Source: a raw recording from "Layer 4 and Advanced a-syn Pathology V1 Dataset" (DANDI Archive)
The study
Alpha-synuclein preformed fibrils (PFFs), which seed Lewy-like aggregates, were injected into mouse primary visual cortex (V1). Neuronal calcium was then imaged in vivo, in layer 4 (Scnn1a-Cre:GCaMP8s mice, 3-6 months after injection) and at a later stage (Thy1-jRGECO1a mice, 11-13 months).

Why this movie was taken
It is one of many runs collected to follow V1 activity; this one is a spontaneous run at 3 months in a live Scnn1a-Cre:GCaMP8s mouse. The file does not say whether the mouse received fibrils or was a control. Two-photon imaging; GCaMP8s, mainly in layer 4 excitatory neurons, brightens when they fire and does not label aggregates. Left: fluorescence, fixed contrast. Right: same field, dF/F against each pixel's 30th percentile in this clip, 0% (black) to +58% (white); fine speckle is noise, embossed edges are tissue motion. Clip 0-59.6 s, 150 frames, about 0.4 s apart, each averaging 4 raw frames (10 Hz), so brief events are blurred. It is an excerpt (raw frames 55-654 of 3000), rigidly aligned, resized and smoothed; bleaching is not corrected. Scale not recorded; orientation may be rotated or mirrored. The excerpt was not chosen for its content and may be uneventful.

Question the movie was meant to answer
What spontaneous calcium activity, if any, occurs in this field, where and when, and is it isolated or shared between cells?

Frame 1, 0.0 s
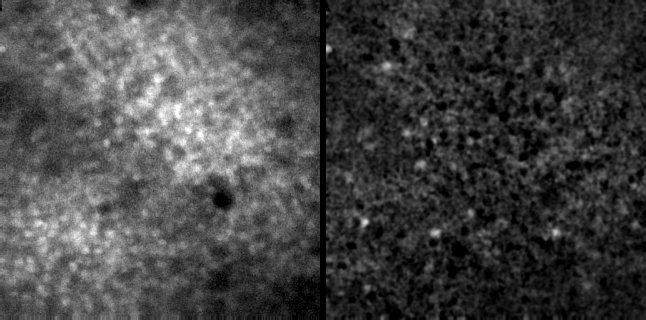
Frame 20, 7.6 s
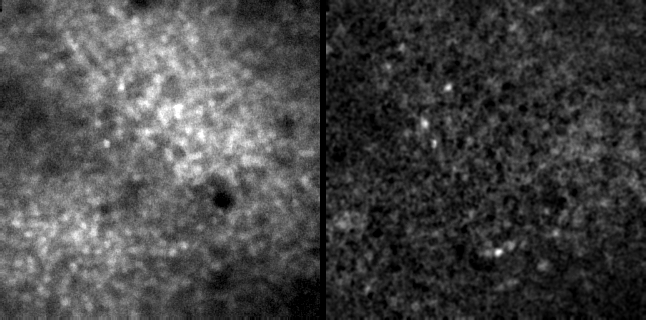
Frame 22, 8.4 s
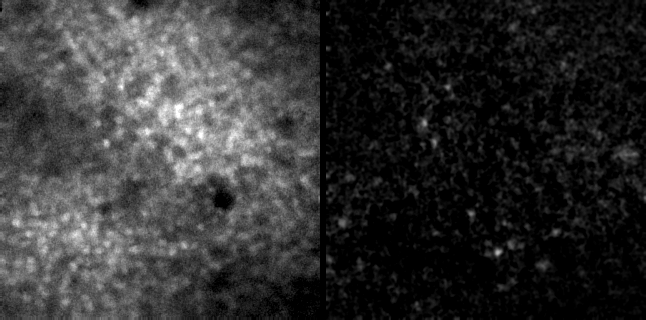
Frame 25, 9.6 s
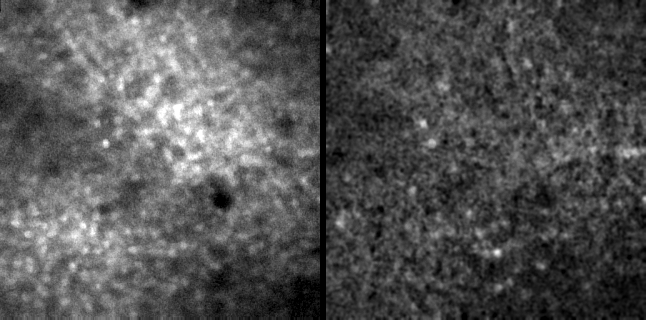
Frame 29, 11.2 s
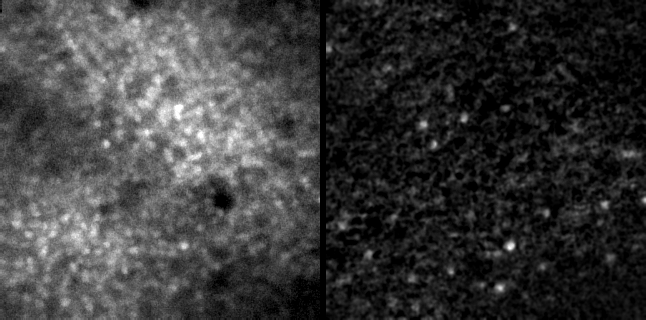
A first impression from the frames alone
Soma-sized dark holes early in the clip sit where two neurons later become strongly and repeatedly active. Seen: in dF/F close-ups at 0-3.2 s, and again at 21.6, 22.0 and 25.2 s, a compact spot darker than surrounding neuropil sits below-left of the vessel. The same spot is bright at 28.8, 34.0-36.4, 38.8-40.8 and 50.8-57.6 s. A second dark spot at the lower left at 0-7.6 s matches the neuron that becomes bright at 22.0 s and again at 34-36 and 54-56 s. Inference: each dF/F baseline is the pixel's 30th percentile over the clip, so a cell that is raised for much of the later clip looks negative while it is still quiet. The holes may therefore mark neurons that switch from a low to a long-lasting higher calcium state, possibly a change in excitability or drive. The notes do not mention this. The main alternative is slow depth drift bringing these somata into the plane; release from inhibition is only a guess.

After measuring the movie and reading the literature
Dark spots are quiet cells before later activity
Two nerve cells look like dark holes early in the clip mainly because the display divides each pixel by a level that the cell's later brightness has raised; a lasting switch in the cells is not shown, and slow focus drift is not ruled out.

Two tests the claim most needs could not be run: a depth estimate, and the full 3000 raw frames. What follows is limited to two neurons in one 60 s excerpt.

Both named holes are real pixels (2 of 2) and lie on somata that are visible and brighter than their surroundings from the first frames. They are not missing or demonstrably suppressed cells.

The first reader's account of the display is right. Each pixel is divided by its 30th percentile over the clip, and both cells are raised for nearly half of it. The first 3.6 s therefore read -12.6% and -9.4%. Taking the same percentile from only the first half leaves about -3% for each. So baseline and excerpt choice produce most of the depth. Lower percentiles also remove the holes, though that is partly arithmetic.

A switch to a lasting state is not established. The lower-left neuron falls near 43 s to within 4-7% of its start and rises again; that residue is about the spread seen between sites (SD 4.4%). The neuron below the vessel was raised at 8-20 s, returned to within 1.1% of its start at 22-26 s, and rose near 27 s. After that its sustained trough was 1.51 against 1.28, and more than half of its hole depends on this raised floor. It is the largest rise of 254 sites, with p = 0.021 on one measure and 0.24 on another. Only 1 of 254 sites rises more than 10%, no more than chance.

Drift remains the serious rival. Static structure changes throughout, and regressing out a drift index abolishes both holes, although that index absorbs any slow trend. Timing argues against drift as the main cause of the bouts: the first neuron jumps while drift moves from 0.48 to 0.56, and the second falls with drift unchanged. Drift may still explain some of the first neuron's late floor.

Start-of-clip holes appear in 5 of 5 other movies: 33 across six movies against 5 at the end, and 28 of the 33 never return within 3%. Part of this may be settling or bleaching; part is selection for a low start. The baseline account is therefore claimed for the two cells, not for all 33.

No paper for the dataset was found. The nearest opened work, PMC7815594, already describes baseline-dependent errors in tonically active cells; nothing beyond an instance is left as new. Injection status is unknown, so nothing links this to fibrils.

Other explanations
1. Slow depth drift. For: static structure changes steadily (first-to-last correlation 0.93); the local drift index correlates with A (r 0.71) and B (0.77), and regressing it out turns both holes positive (+8.2%, +5.1%) and A's floor rise falls to 1.6%. That regression cannot discriminate, because the index is built as early-to-late change and absorbs any slow trend. Against: A is at its early level at 48% of local drift and then rises 1.33 to 1.75 while drift goes 0.48 to 0.56; B falls from 1.55 to 1.35 with drift 0.79 in both epochs; soma centroid and size are stable. About 10% as main cause of the bouts, about 50% as contributor to A's late floor.
2. Lasting change in excitability or drive. For: A's floor rise of 17% is the largest of 254 sites and exceeds a circular-shift maximum on that metric (p = 0.021). Against: p = 0.24 on a percentile metric; only 1 of 254 sites rises by over 10%, no more than chance (p = 0.26); A returned fully at 22-26 s. The null also breaks drift, so neither p value favours biology over drift. About 8% for A, under 3% for B.
3. Release from inhibition: no inhibitory measure. Under 3%.
4. Settling or bleaching at clip start. For: 33 start holes against 5 end holes over 6 movies; 28 of 33 never return within 3%; field mean falls 357 to 319. Holes were selected for a low start, which biases this. May account for part of the shallow holes and a few percent in A and B. Cause untested.
5. Lateral motion: residual shifts at most 0.55 px; unlikely.

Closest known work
Nearest opened: PMC7815594 (Vanwalleghem et al. 2021, passages read). Same: tonic firing raises baseline fluorescence, and the choice of dF/F baseline creates artefacts of sign. Differs: zebrafish and simulated inhibited neurons with a moving baseline; here quiet epochs look negative under a fixed percentile. Left as new: only these two cells as an instance; no new principle.
PMC7318612 (passages read): axial displacement changes apparent calcium signals in V1 boutons. Same: the main rival. Differs: movement-linked, with a reference stack absent here.
PMC8643497 (passages read): alpha-synuclein seeding, GCaMP6s, sliding 8th-percentile correction and low-band F0. Differs: striatal seeding, nine months; no within-run floor switch in the passages read.
PMC10060165 (jGCaMP8, not opened, abstract opening only): very fast kinetics, so bouts lasting seconds are not obviously indicator decay.
PMC8376248 (not opened, abstract only): ensemble changes across sessions, not within a minute.

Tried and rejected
Results against the baseline reading: (a) drift regression removes both holes; (b) 28 of 33 start-of-clip holes never return within 3%, and B itself stays 4-7% above its start; (c) among the 6 main-movie holes only A and B come within 1% of their 10th percentile, the other 4 stay 2-5% below (-5.2%, -2.4%, -4.0%, -2.0%); (d) hole depth correlates only -0.27 with 30th/10th-percentile spread; (e) A's floor rise gives p = 0.021 on one metric and 0.24 on another.
My earlier statement that B returns to its starting level was too strong and is withdrawn.
Not used as evidence: the constant-floor toy model for A (it fixed the percentile by construction) and the absence of dips below a 5th percentile (nearly arithmetic).
Not discriminating: circular shifting breaks slow trends, so it does not separate drift from biology.
Different field, so no reference: rec_16238794. Not testable: fibril versus control, raw frames outside the excerpt, z-stack.

